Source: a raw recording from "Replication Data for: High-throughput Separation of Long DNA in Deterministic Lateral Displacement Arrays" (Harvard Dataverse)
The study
The authors push purified, stained DNA of different lengths through PDMS pillar arrays (deterministic lateral displacement: each pillar row is slightly shifted, so large objects may be moved sideways while small ones follow the flow). They vary DNA length, concentration and flow speed. There are no cells; motion is passive.

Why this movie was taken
It is one of a pressure series of outlet views of phage T4 DNA (166 kbp) at high concentration (23 µg/mL, sample in 0.26x TE, water as running buffer), to be compared with a 2.3 µg/mL series in about 5x TE; salt therefore differs too. Pressure 50 mbar, mean gap speed about 300 µm/s, flow bottom to top (inferred). Sample enters along one side, beside DNA-free buffer. Grey is widefield fluorescence of YOYO-stained DNA; pillars (pitch about 18 µm, gaps 2.8 µm) are unstained. 10x, 1.6 µm/pixel; 220 consecutive frames, 101.7 ms apart, 48.84-71.12 s of a 120 s recording; exposure 100 ms. Flow start is unknown. Moving DNA is blurred and apparent pattern motion may be aliased; single molecules are not expected to be resolved.

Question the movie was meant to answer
How is the DNA distributed across the array width near the outlet at this concentration and speed, and does that distribution change over time?

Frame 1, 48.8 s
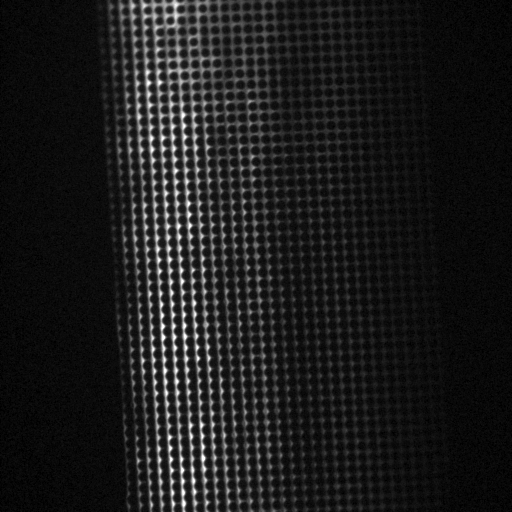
The system is a solution of purified T4 DNA flowing through a pillar array, with no cells and no active motion. Each 166 kbp molecule is a flexible coil that shear can stretch and that recoils when released. In deterministic lateral displacement, each pillar row is slightly shifted, so coils that act as large objects are bumped sideways while small ones follow the flow. At 23 µg/mL and low salt, neighbouring coils probably overlap, so they may deform together and push back on the flow. The test is where this DNA sits across the array near the outlet, and whether that position holds over time.

The DNA is already spread very unevenly. YOYO signal peaks in a band a few lanes in from one sidewall, fades at the wall itself, falls to a shoulder mid-array and continues as a faint tail to the far side. Through most of the field the DNA runs in streaks along the flow-aligned lanes. Toward the presumed downstream end it also fills the spaces between successive pillars, and the band's edge turns patchy. This suggests local disturbance of the orderly lanes, perhaps by elastic stresses, though one frame cannot separate that from a fixed obstruction. Lateral displacement could explain the band, but so could the sample's entry position.

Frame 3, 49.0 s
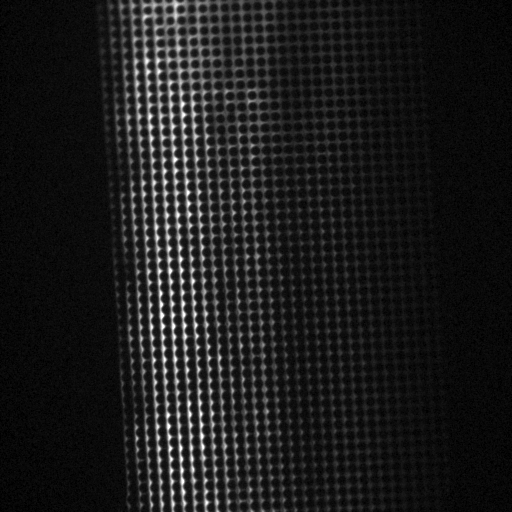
The dense DNA near the outlet keeps its overall distribution across the array, while concentration steps move downstream along the lanes everywhere in view. Within 0.2 s, DNA-rich segments upstream advance about two pillar rows, roughly 160-210 µm/s. Near the outlet they advance only about one row, roughly 70-110 µm/s, and with them the boundary between filled lanes and a DNA-poor patch along the far edge of the main band. DNA just beyond that edge also becomes more concentrated around a few pillars.

The direction fits the inferred flow, and both rates are plausible for a pattern carried through fast gaps and the slower, wider spaces between them. Movement of the patch weakens the idea that a fixed obstruction alone sets the patchiness, because a static blockage should leave it in place. Crowded coils that stretch in the gaps and recoil between them could store enough elastic stress to make the flow fluctuate, but that remains a guess. The orderly streaks upstream are thus moving trains of DNA, and the band has not moved sideways.

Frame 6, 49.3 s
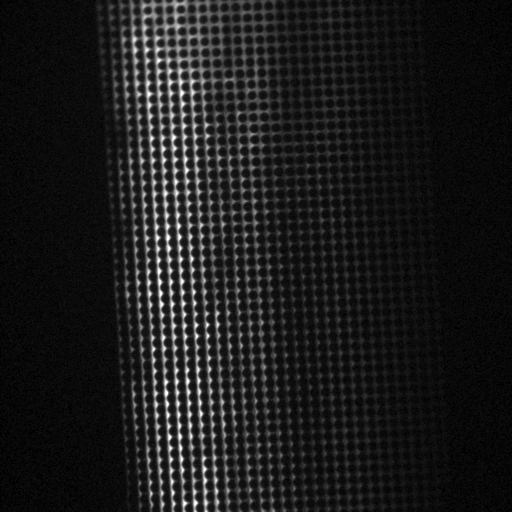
The DNA pattern keeps travelling downstream, at speeds that depend on where it is. Along the wall-side fringe of the dense band, the point where a dim lane becomes DNA-rich advances about three to four pillar rows in 0.3 s, roughly 180-210 µm/s. That is below the mean gap speed of 300 µm/s, as expected for DNA that must also cross the wider, slower spaces between gaps. Segment ends on the band's opposite flank advance at a similar rate upstream, near 200-230 µm/s.

The steady advance fits concentration differences swept along by the flow. The segments are many rows long with distinct ends, so each can be followed from frame to frame. Crowded coils exchanging stress across lanes might create them, but an uneven supply from upstream would look similar. Near the outlet, the DNA-poor patch moves less, perhaps one to two rows, so local flow there may be slower. A few faint bridges between lanes stay put, possibly DNA caught on pillars. The cross-array distribution itself holds.

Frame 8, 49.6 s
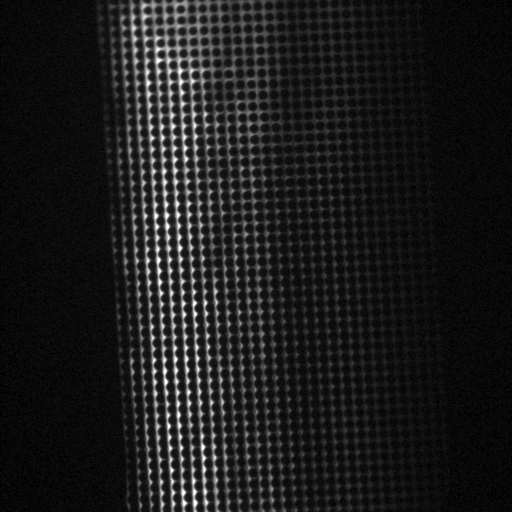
The DNA-rich segments keep flowing toward the outlet while each stays in its own lane, and the lanes do not share one speed. In the outermost, DNA-poorest lane at the wall, segments advance about three to four pillar rows in 0.2 s, roughly 270-350 µm/s. In the next lanes they advance about two rows, roughly 150-230 µm/s, and in the dense core one to two rows, roughly 90-160 µm/s. The band's inner-flank segments also move downstream, without visible sideways drift over so short a time.

This supports passive transport along the lanes. Faster motion where DNA is sparse would suit a more viscous, crowded core, though the speed of a pattern need not equal that of the fluid. It does not reveal whether crowded coils or an uneven supply created the segments.

Near the outlet, DNA still fills the spaces between pillars and the edge of the DNA-poor patch advances only about one row, near 80-90 µm/s. Local conditions, perhaps slower flow or entangled coils exchanging between lanes, probably hold it back. The overall cross-array distribution is unchanged, but 0.2 s is too short to call it steady.

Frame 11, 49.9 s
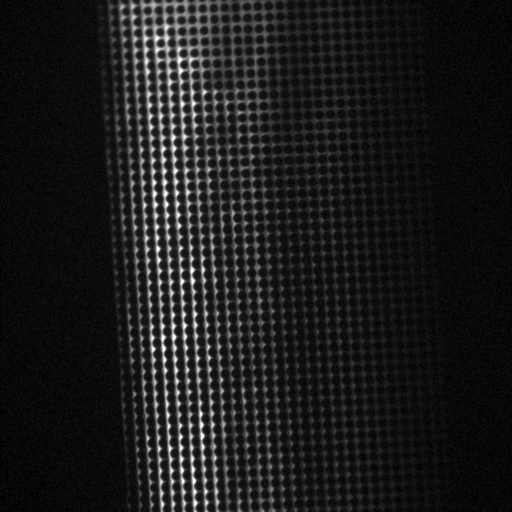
The DNA keeps flowing toward the outlet as concentrated segments within its lanes, while the disturbed zone evolves more slowly. On the dense band's inner flank, segment ends advance about three rows in 0.3 s as they approach the disturbed zone, roughly 170 µm/s. Further upstream the same lanes carry segments at roughly 190-250 µm/s, as fast as the wall-side fringe. The inner flank is therefore not slow along its whole length.

Near the outlet, the upstream edge of the DNA-poor patch advances only about one to two rows, roughly 90-100 µm/s, and sharpens. DNA now outlines pillars in lanes beside the main band, forming a stepped front against the patch. The segments thus lose about half their speed within the last rows of these lanes. A wave of stress or crowding among overlapping coils, with molecules passing through it, could produce such a slow boundary, but locally slow flow would look similar.

The band's position across the array holds, so these changes redistribute DNA mainly along the flow.

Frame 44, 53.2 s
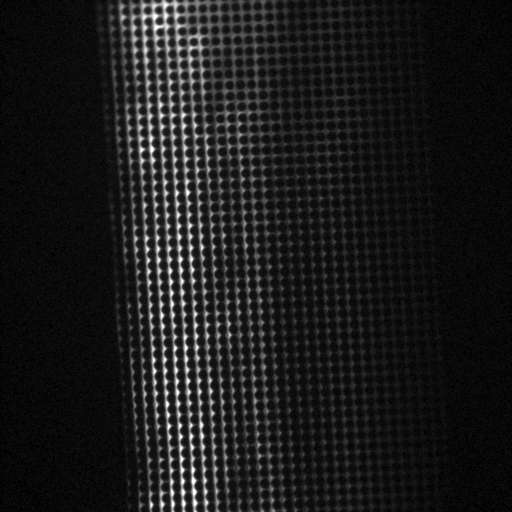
The DNA near the outlet has held most of its distribution for 3.3 s while its finer structure has been renewed and the wall-side edge has thinned. At the measured speeds, material swept along the lanes would have crossed much of the field in that time. The molecules in view are therefore probably mostly new, yet the peak remains in the same few lanes near the wall, with the mid-array shoulder and faint far-side tail still in place. The outermost wall-side lane, however, has lost about a third of its DNA signal while the core has not, so this is a local loss rather than a dimmer lamp.

Downstream, DNA still fills the spaces between pillars, and a stepped front again borders the DNA-poor patch beside the band, within a row or two of its earlier position but fainter. It is not the same front. Successive fronts have come down these lanes from upstream, slowed on reaching the outlet zone and faded, so fronts collect where their motion slows.

Repeated stress build-up and release among overlapping coils would suit this, but uneven supply entering a zone of slower flow would look similar.

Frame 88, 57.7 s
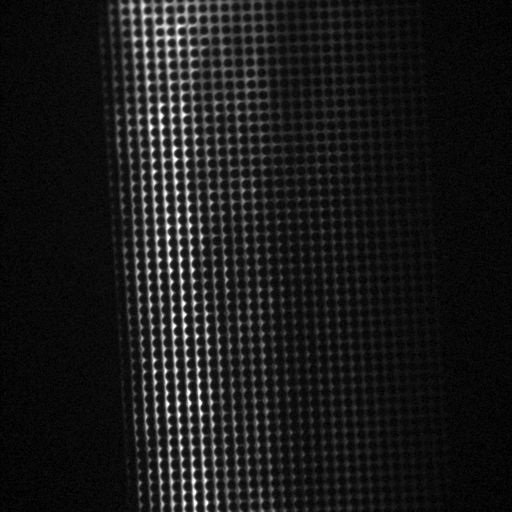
The DNA keeps its main cross-array profile for another 4.5 s while concentration steps pass along it. The peak stays within about a lane of its earlier place, and the mid-array shoulder and faint far tail persist. The outermost wall-side lane keeps thinning, to about half its starting signal, and the tail is slightly dimmer.

Within the dense band, steps from DNA-rich to dimmer segments span several neighbouring lanes at some moments and advance about one pillar row per frame, near 170 µm/s. A second step follows about five rows behind the first, so roughly 0.5 s later. Over the whole interval, though, the segments arrive irregularly, from under one to more than two seconds apart within a lane, so this is not a regular wave.

At 56.7 s a DNA-poor patch beside the band lay several rows upstream of the 53.2 s front; it then drifted downstream and faded, leaving that region fairly evenly filled. Patches therefore travel through the outlet zone, which weakens a local defect as their source. Steps shared across lanes suit elastic coupling between overlapping coils, probably, but a pulsing supply remains possible.

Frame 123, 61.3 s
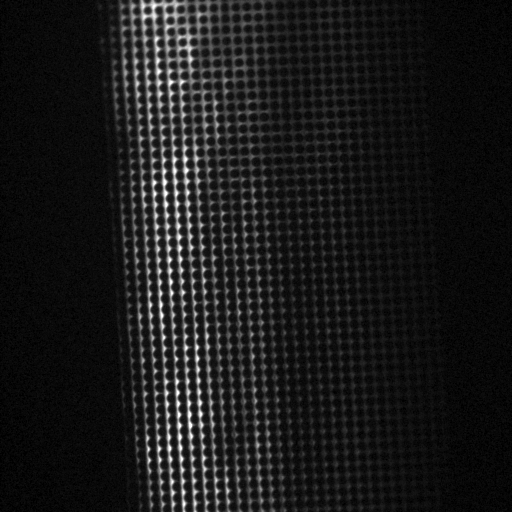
The DNA keeps its main cross-array distribution for another 3.6 s, while the patchy state beside the band has returned. The peak still lies within about a lane of its earlier place near the wall, with the mid-array shoulder and faint far tail in place; the outermost wall-side lane has thinned further, to about 40% of its starting signal. At 57.7 s the region along the band's inner flank near the outlet was fairly evenly filled. Now DNA-poor gaps and an oblique, stepped front cut into it, set further upstream in lanes farther from the wall.

Inside the band, a DNA-rich segment spanning several lanes advances about ten rows in 1 s, near 170-180 µm/s. It trails the segment ahead by roughly nine rows, so the spacing stays irregular.

Lane-to-lane speed differences are enough to tilt a front in this direction. Near the outlet the pattern travels at roughly 85-95 µm/s on the inner flank, 120 in the core and 215 in the fringe, so a step that started level across the lanes would lag on the flank. Crowded coils may pass stress between neighbouring lanes and add to this, but the tilt alone does not show it.

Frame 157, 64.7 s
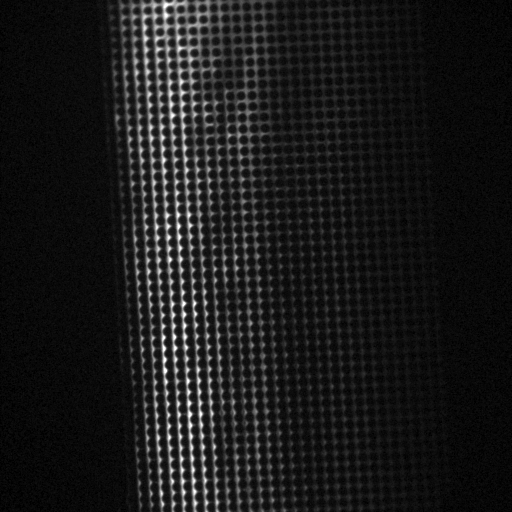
The DNA keeps its main place across the array for another 3.4 s, while its inner flank brakes near the outlet and the wall-side fringe does not. The peak remains within about a lane of its earlier position, with the shoulder and faint tail preserved, but the outermost wall-side lane now holds under a third of its starting signal and its neighbour about two thirds. Near the outlet, the oblique front has given way to a DNA-poor pocket, with the dense band on one side and a DNA-rich strand within the mid-array shoulder on the other.

On the wall-side fringe, one isolated DNA-rich segment advances about eleven rows in 1.0 s, roughly 200 µm/s, with little slowing. Along the inner flank, by contrast, a DNA-rich front bordering the pocket creeps only about two rows in 0.5 s, near 70 µm/s. Yet upstream those same flank lanes carry DNA at roughly 190-220 µm/s, so the slowness belongs to the outlet zone and not to the lanes as a whole.

This braking would shear and tilt fronts. The slow front could be a crowding or stress wave with molecules passing through it, or locally slowed flow; pattern speed alone cannot decide.

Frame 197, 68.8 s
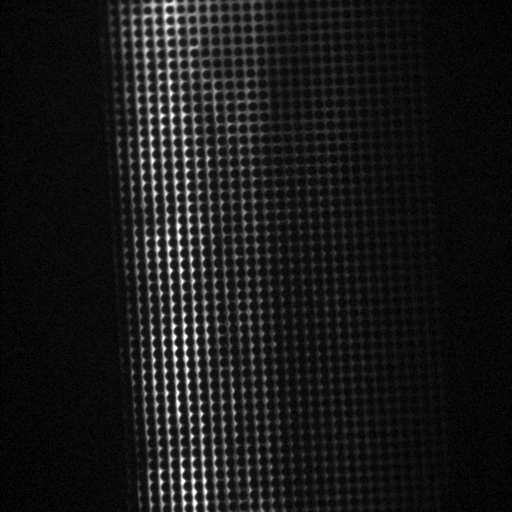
The DNA still peaks in the same lanes after another 4.1 s, and so across the 20 s watched so far, but its wall-side edge has thinned and the patchiness near the outlet has changed state again. The peak stays within about a lane of its earlier place, and the shoulder and faint far tail persist. The outermost wall-side lane holds little more than a quarter of its starting DNA signal and the next lane just over half. The far tail is down by about a fifth, while the core has not dimmed. The DNA-poor pocket and the strand beside it have given way to a dimmer, more even fill around the pillars, so neither was a lasting feature.

In the wall-side half of the band, a DNA-rich segment spanning several lanes moves downstream about four or five rows in 0.4 s, roughly 200 µm/s. A stepped edge in the mid-array shoulder then creeps only a row or two in about 0.6 s. The contrast between fast band and slow flank near the outlet therefore recurs.

This suits intermittent crowding among overlapping coils, probably with stress passed between lanes, but locally slower flow or uneven supply remains possible. The patches average out, whereas the edge loss does not; a slowly narrowing or weakening sample stream could cause it. Neither shows whether pillar sorting or entry position set the profile.

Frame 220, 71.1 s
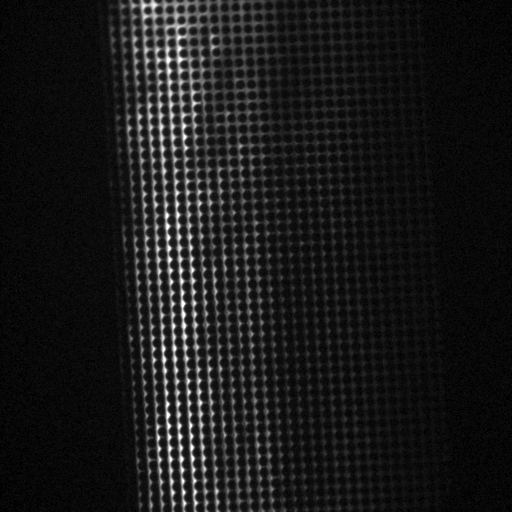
The DNA keeps its peak in the same lanes to the end of the 22 s record, with the shoulder and faint tail in place, while the patchy state near the outlet returns. The slow loss at the wall has flattened out, leaving about a quarter of the starting signal in the outermost lane and half in the next.

By 70.4 s, DNA-rich bridges link several neighbouring lanes at the band's inner edge. In one lane there, DNA arrives from upstream and then stalls within about a row for roughly half a second, while DNA a lane or two closer to the wall keeps moving. A concentrated spot further downstream creeps about three rows in 0.6 s. Meanwhile, a DNA-rich segment in the wall-side fringe advances at roughly 220 µm/s.

DNA held between lanes while DNA nearby streams past suits transient crowding or entanglement, probably in slower flow, and argues against supply pulsing alone. Stress itself is not measured here. The core of the profile is steady on average but locally unsteady, and its wall-side edge has thinned. Whether pillar sorting or entry position set it needs inlet views and the dilute series, where salt differs too.

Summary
Pressure carries stained T4 DNA coils passively through a pillar array, where they probably stretch in the gaps and relax between them. Throughout 48.8-71.1 s, the DNA kept a dense band peaking in the same one or two lanes near one wall, a mid-array shoulder and a faint far-side tail, while the outermost wall-side lanes steadily lost DNA.

DNA-rich and DNA-poor segments moved downstream throughout. Upstream they travelled at about 175-190 µm/s in the dense core, 200-250 µm/s on both flanks and roughly 200-340 µm/s in the sparse outermost lane, so the pattern ran slowest where DNA was densest. Near the outlet the inner flank fell to about half its speed, roughly 100 µm/s, and there DNA-rich patches also drifted about one lane away from the wall over about a second. Segments can be followed continuously across the field, so these speeds are not aliased. Fronts recurred irregularly, about 0.6-3 s apart.

The patchy outlet state changed repeatedly: stepped front at 53.2 s, fairly even fill at 57.7 s, oblique front at 61.3 s, DNA-poor pocket at 64.7 s, dimmer fill at 68.8 s, bridges by 70.4 s. Overlapping coils exchanging stress could explain this, but stress was not measured, and uneven supply or locally slow flow remains possible.

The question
The movie answers this clearly for the average distribution and partly for its cause. DNA is concentrated toward one side, peaking a few lanes inside the wall and falling through a shoulder to a faint tail. The peak stays within about a lane for 22 s, but the profile is not fully steady: the outermost lane loses about three quarters of its signal and the next about half, the far tail loses about a fifth, and the core holds.

Locally it also fluctuates, most visibly as patches at the band's inner flank near the outlet. In the 10 mbar recording of the same concentration and salt, the peak lies within about a lane of the same place but the mid-array shoulder is much weaker, so the shoulder probably depends on flow speed. Without inlet views, the movie cannot separate pillar sorting from entry position. Nor can it isolate concentration, because salt differs in the dilute series.

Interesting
1. Inner-flank segments lose half their speed near the outlet at 50 mbar, but only about 15% at 10 mbar. I am confident of the slowing and unsure of the cause. Crowding or elastic waves that grow with speed would fit; in other DNA-filled arrays, local flow inside concentration waves differs from the bulk direction [PMC10603618]. Tracer beads in another colour would compare fluid and front speeds.

2. Near the outlet, DNA surrounds pillars even in the faint far tail, whereas upstream it runs in streaks. The same fill appears at 10 mbar, and in both recordings the DNA signal per row rises by about half toward the outlet. That points to a fixed feature, such as fluid slowing and spreading sideways at the array's end, more than to speed-driven crowding, although focus could contribute. Repeating with dilute DNA at matched salt would test this.

3. The outermost wall-side lanes dim gradually and almost steadily. I am confident of the loss, because the core does not dim, and unsure of the cause. DNA could be shifting slowly off the wall, or the sample stream could be narrowing or weakening, since the total falls by about 12%. Lane averages over the full 120 s, with simultaneous inlet imaging, would decide.

